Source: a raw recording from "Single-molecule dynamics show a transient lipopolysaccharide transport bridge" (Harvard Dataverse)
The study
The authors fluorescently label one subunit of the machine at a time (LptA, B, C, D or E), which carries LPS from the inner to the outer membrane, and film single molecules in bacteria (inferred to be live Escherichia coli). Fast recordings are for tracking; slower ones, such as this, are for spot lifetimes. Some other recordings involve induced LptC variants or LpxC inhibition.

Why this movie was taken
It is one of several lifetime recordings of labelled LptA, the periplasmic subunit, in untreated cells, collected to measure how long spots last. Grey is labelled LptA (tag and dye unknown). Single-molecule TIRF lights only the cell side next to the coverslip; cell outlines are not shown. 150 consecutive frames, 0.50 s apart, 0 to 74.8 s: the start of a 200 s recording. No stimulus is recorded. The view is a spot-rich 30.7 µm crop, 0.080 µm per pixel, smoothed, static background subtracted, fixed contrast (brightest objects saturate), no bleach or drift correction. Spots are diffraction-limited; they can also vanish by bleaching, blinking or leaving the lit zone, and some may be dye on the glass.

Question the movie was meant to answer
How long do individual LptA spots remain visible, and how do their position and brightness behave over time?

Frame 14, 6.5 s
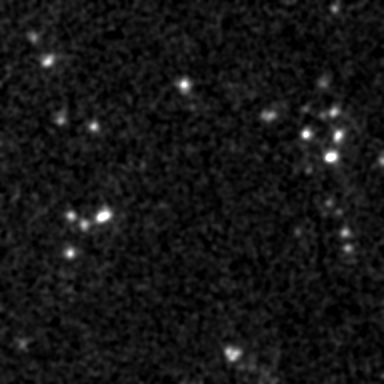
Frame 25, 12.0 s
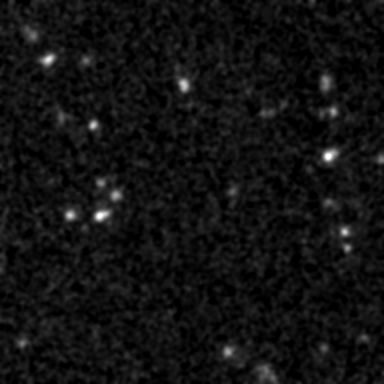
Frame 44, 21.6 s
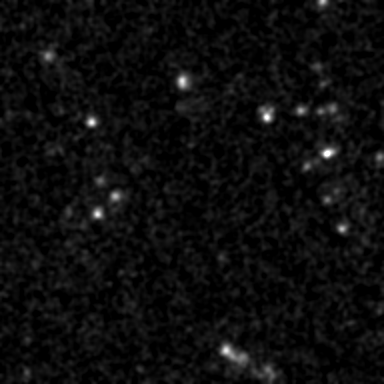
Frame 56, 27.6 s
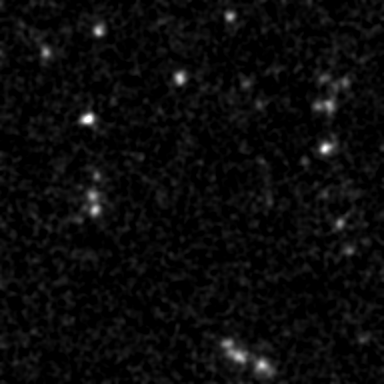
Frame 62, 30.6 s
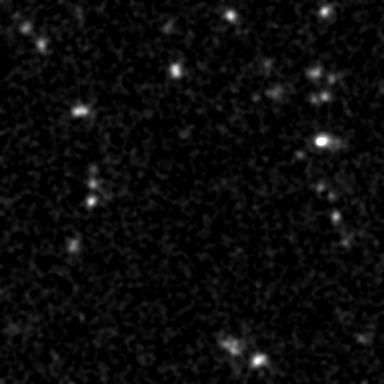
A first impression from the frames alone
One site at the end of the bottom chain seems to refill at the same place in the cell after the cell has moved about 2 µm. The frames show compact LptA at the lower end near 2.0 s, for much of 29.6-38.2 s, and again at 74.8 s. With the shared shift of the lasting spots removed by eye, these positions agree within roughly 0.2-0.3 µm. The spacing to the upper peak is also nearly the same at 2.0 and 74.8 s, about 2.9 µm. In between, signal is often elsewhere: near 12.6-17.1 s the lower peak lies about 0.8-1 µm inward, and at 55.2-57.2 s it is faint and spread. Because the place travels with the cell, a blinking dye on glass cannot explain it. Inference: a lasting receptor, such as an LptD-containing or half-built bridge, may capture successive LptA molecules. Confinement at a cell pole could also return mobile LptA to one place.

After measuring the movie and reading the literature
Claimed refilled LptA site is not one place
The LptA spot said to reappear at one place is at least two places about a third of a micrometre apart, and the "moved cell" is the whole picture drifting; a nearby spot does repeat more tightly, but blinking of the dye was not ruled out.

The tests that would settle the mechanism, dye blinking in fixed cells, LptD in a second colour and cell outlines, could not be run. The placement test that could be run did not support the claim.

LptA is the periplasmic piece of the LPS bridge. If a fixed partner captured one LptA after another, spots should return to exactly one place in the cell. The first reader saw this at the lower end of the bottom chain at about 2 s, 30-38 s and 75 s, after the cell had moved.

The movement belongs to the whole picture: lasting spots shift together by about 2.2 µm, fastest near 29 s. Dye on glass would travel too, so the argument excluding it fails.

Of the three named visits, two may coincide (0.18 µm apart, within early drift error). The third lies 0.28-0.33 µm from them, and 0.27-0.40 µm whichever single reference spot is used. A synthetic blinking spot was localised within 0.01 µm. At 2.0 s there are two lower spots, and the constant 2.9 µm spacing depends on which upper peak is chosen.

The lower zone is 1.13 µm² and holds 15 episodes. Eight of 14 later ones lie within 0.30 µm of an earlier one, where random placement gives 8.6. Agreement by eye within 0.3 µm is thus expected. The test is weak, however: if only three episodes shared a site it would detect them 15% of the time.

Against my reading, a neighbouring outer place holds five of the 15 episodes within 0.02-0.11 µm. Tight returns exceed chance only marginally (p 0.04 at a 2 s gap, 0.10 at 5 s, 0.26 at 10 s), and the place was picked afterwards. One blinking, anchored molecule would look the same. I first read the glow at this corner in spotless frames as cell-end geometry; with weak corner spots excluded it is no longer the brightest point, so I withdraw that.

After 20 s of darkness, revisits exceed a local null in one of three other LptA movies and in the one LptB movie, not in this movie. This speaks neither for nor against a bridge site, since LptB is in the same machine and blinking is uncontrolled.

The nearest paper opened reports LptD islands and immobile outer-membrane proteins (PMC11912417), so a fixed partner is plausible in principle. The source paper could not be read.

Seen: spots that come and go at several places in this one zone. Untested: why. The single refilled site, as named, is not there.

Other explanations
Tests the claim needs and that could not be run: dye blinking in fixed cells, LptD in a second colour, cell outlines. The placement test could be run and did not support the claim.
1. One anchored, blinking LptA (or a few) at the outer place: about 45% for those 5 episodes. For: they agree within 0.02-0.11 µm; dark gaps between them are roughly 2.5-12 s. Against: amplitude differs (75-121 vs 242).
2. Fixed receptor capturing successive LptA: about 10%. For: LptD islands and immobile outer-membrane proteins in E. coli (PMC11912417); other2 exceeds its null. Against: third named visit is elsewhere; LptB shows an excess as well, although LptB belongs to the same machine, so this does not exclude a bridge site.
3. Dye on glass: about 10% for some episodes. The first reader's exclusion is invalid, because drift moves glass and cells together. Against: the spots lie in a chain with mobile haze.
4. Cell-end geometry: about 25% for the weaker outer episodes. I first cited a glow at the outer corner in spotless frames. That was partly circular: those 25 frames still held weak corner spots. With no corner spot allowed (16 frames) the brightest point moves about 0.8 µm away, to (355, 250), and the corner (49) is no brighter than the named sites (51-54). This evidence is withdrawn.

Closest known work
Nearest opened: PMC11912417 (passages read). E. coli LptD forms randomly distributed islands; outer-membrane proteins and LPS are immobile. Same: a plausible fixed partner. Differs: antibody 3D-SIM, no LptA dynamics or revisits. What would be left as new is repeated LptA capture at one site, which is not established here.
PMC11940910 (passages read): B. subtilis PBP residence times within 120 nm, with a bleaching caveat. Same: dwell logic. Differs: protein, organism, no site reuse.
PMC8727689 (passages read): LptA is degraded when the machine is incomplete; bulk biochemistry.
PMC5147803 (abstract only): confined TonB and FepA mobility, with cell-curvature artefacts.
PMC10842706 (source): not openable.

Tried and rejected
First drift estimate left about 2.5 px of error, refined with four lasting spots. Fits of saturated episodes diverged and were replaced by clipped fits. Bottom listing in a check used a wrong window; discarded. The corner-glow argument from a check failed a stricter test; withdrawn. No duplicated frames.
Could processing produce it? Drift makes the apparent 2 µm 'cell movement'. The crop edge hides the zone's outside early. Projection onto one plane and the roughly 0.24 µm blur (sigma 3 px) can merge separate molecules. Saturation affects the brightest fits. Picking 3 stills out of 150 frames can make a match.
Null limits: local short-lived peaks may include the same spot; the hull null assumes uniform placement and uses the same localisations, and linking may split one molecule into several episodes.

